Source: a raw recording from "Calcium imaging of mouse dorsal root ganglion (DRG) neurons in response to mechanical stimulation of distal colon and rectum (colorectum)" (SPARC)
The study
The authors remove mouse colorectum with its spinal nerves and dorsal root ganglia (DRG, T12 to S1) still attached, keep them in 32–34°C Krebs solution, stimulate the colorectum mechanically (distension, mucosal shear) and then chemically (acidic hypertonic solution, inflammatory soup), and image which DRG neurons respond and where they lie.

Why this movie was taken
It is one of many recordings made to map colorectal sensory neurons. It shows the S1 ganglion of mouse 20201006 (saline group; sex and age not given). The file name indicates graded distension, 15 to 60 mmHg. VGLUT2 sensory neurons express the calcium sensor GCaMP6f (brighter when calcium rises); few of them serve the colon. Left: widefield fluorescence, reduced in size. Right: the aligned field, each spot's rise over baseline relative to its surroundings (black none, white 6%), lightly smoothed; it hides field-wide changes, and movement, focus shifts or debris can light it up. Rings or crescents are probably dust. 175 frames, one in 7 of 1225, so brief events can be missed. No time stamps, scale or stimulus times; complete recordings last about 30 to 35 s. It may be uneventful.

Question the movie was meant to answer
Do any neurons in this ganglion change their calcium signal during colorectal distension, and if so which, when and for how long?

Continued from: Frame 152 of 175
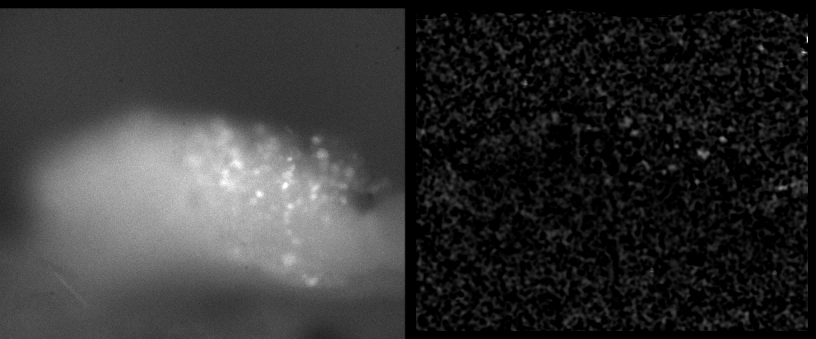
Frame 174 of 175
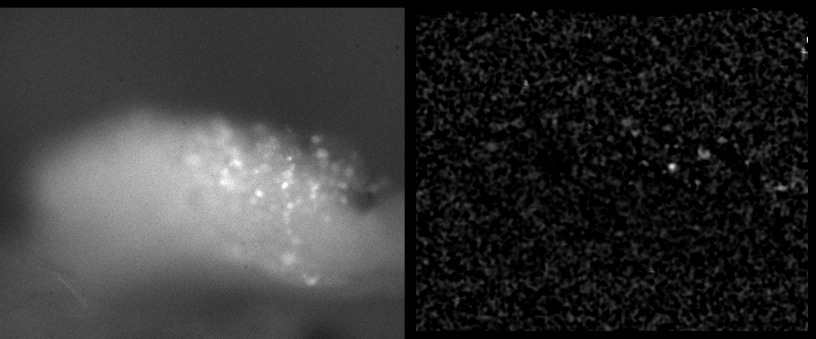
The first neuron keeps firing at irregular intervals, with the gut probably at rest. Its last burst flares again at frames 154 to 156 and is gone by 159. After a silence of less than 1 s (if the recording has the usual length), weak rises come at 163 to 165 and 168 to 169, and a strong, compact, filled spot builds from 172 to 174. Each returns to the same site and decays within about a second, so spikes probably arrive in small groups whose calcium is cleared before the next. The last rise takes about 0.6 s, and dust outside the ganglion hardly changes with it, so a tissue shift is unlikely.

The deep neuron near the lower margin brightens once more at frames 160 to 161, for about 0.4 s. The second neuron stays silent or nearly so.

Since the tissue returned at frames 130 to 131 there has been no further pull, yet the first neuron has burst repeatedly. Ongoing discharge therefore explains it better than pressure, though after-effects of the preceding steps remain possible. The paired patches and the glow by the row of small cells hold steady, as focus drift would leave them.

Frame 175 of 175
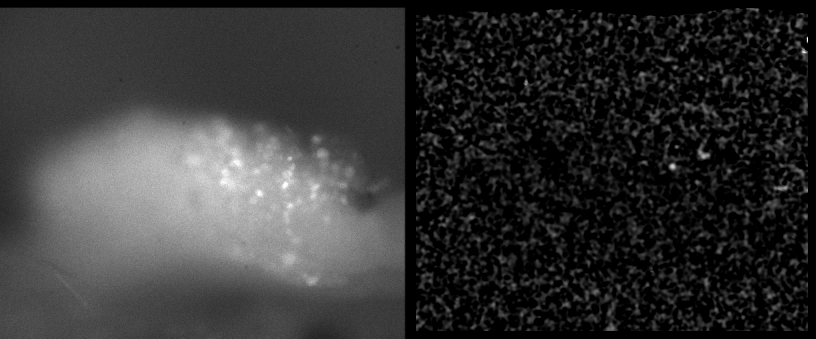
The first neuron still holds calcium from its latest burst as the recording ends. Its soma remains a filled spot at the same site, slightly dimmer than at frame 174. That small drop over about 0.2 s (if the recording has the usual length) could be early clearance or noise, so this burst's duration stays unknown. The speckle is coarser in this last frame, so the fading of the paired patches and the hook shape of the glow by the row of small cells carry little weight.

Across the movie, one neuron probably fires in repeated bursts from about frame 12 to the end. A neighbour fires strongly once from frame 101, with weaker rises near 31 and 141, and a deep neuron near the lower margin gives a double rise at 51 to 62 and briefer ones later. The ganglion's four growing displacements, at frames 8, 40, 73 and 105, probably mark the distension steps. No neuron brightens at each step or more at the higher ones. Such sparse activity would suit the few colonic afferents expected here, but most of it looks like ongoing discharge that neither needs nor follows the stretch.

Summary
S1 sensory neurons carry signals from pelvic targets, including the colorectum, to the sacral cord. Stretch opens mechanically gated channels in colonic endings. Spikes reaching the soma admit calcium through voltage-gated channels, which brightens GCaMP6f until pumps and buffers clear it.

Times below assume about 0.2 s per frame. The ganglion is pulled aside four times, each time further, at frames 8–31, 40–64, 73–97 and 105–129. Two sister recordings of this ganglion and one L6 recording from another mouse shift at the same frames. Each hold then lasts about 5 s, the step length of the published protocol (15, 30, 45, 60 mmHg) [PMC6513768], so these are probably the distension steps. One neuron starts firing about 1 s into the first step and bursts irregularly to the end, during steps, between them and after them. A close neighbour rises strongly at frame 101, peaks at 107 and drains by about 123. A deep neuron near the lower margin rises twice at frames 51–62. Most other somata give no clear response. Patches near the upper margin and by the row of small cells brighten slowly throughout, as focus drift would make them.

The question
Yes, a few neurons change their calcium, but none tracks distension. The first neuron's clear bursts are at about frames 12–17, 20–26, 52–59, 67–78, 83–106, 110–113, 131–138, 148–157 and 171 to the end, with weaker flickers near 35, 47, 64, 164 and 169; they last from about 1 to 5 s. Its mean level is the same inside and outside the probable steps, and it is nearly silent during the highest one. The neighbour's main event (frames 101–123, about 4.5 s) begins about 0.8 s before the fourth step; weaker rises come near frames 31 and 141. The deep neuron's main event falls within the second step only, with brief weak ones near 143 and 160. Low-threshold muscular afferents should respond at all four pressures, and high-threshold ones from 30 mmHg up [PMC6513768]; none of these neurons does. Frames 23, 56, 73, 91, 107, 133 and 174 show the rises best. The pressures are inferred from tissue movement, not recorded, and the movie cannot show whether any of these neurons serves the colon.

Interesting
1. The first neuron fires as much without stretch as with it. Ongoing discharge is the simplest reading, though only about 1.4 s precede the first step, too short to show that it was active beforehand. I am fairly sure of the bursts, less of their cause. Residual gut contraction is less likely if the bath held nifedipine, as in the published preparation [PMC6513768]. A long baseline recording and lidocaine on the nerve, which silenced peripherally driven spontaneous transients in another ganglion study [PMC11017743], would show where the spikes arise.

2. This neuron falls quiet as the third step begins and through most of the fourth, and a rise follows three of four releases within about 0.6 s. Suppression by stretch with rebound, or wall recoil, could explain it. Confidence is low: random alignment does as well about one time in five. Steps of random length and spacing would test it.

3. The neighbour rises as the first neuron declines (frames 101–107). Chance overlap or a shared input could explain it. Coupling through satellite glia seems less likely, since in naive mice these cells do not respond in time with neuronal firing [PMC11024818]. Repeated trials or paired recording would test it.

4. The active neurons sit at dim or hazy sites, while the brightest somata show no clear rise. Bright cells may simply express more GCaMP6f, serve other organs or have high resting calcium. Retrograde tracing from the colon and a final high-potassium challenge would separate these.

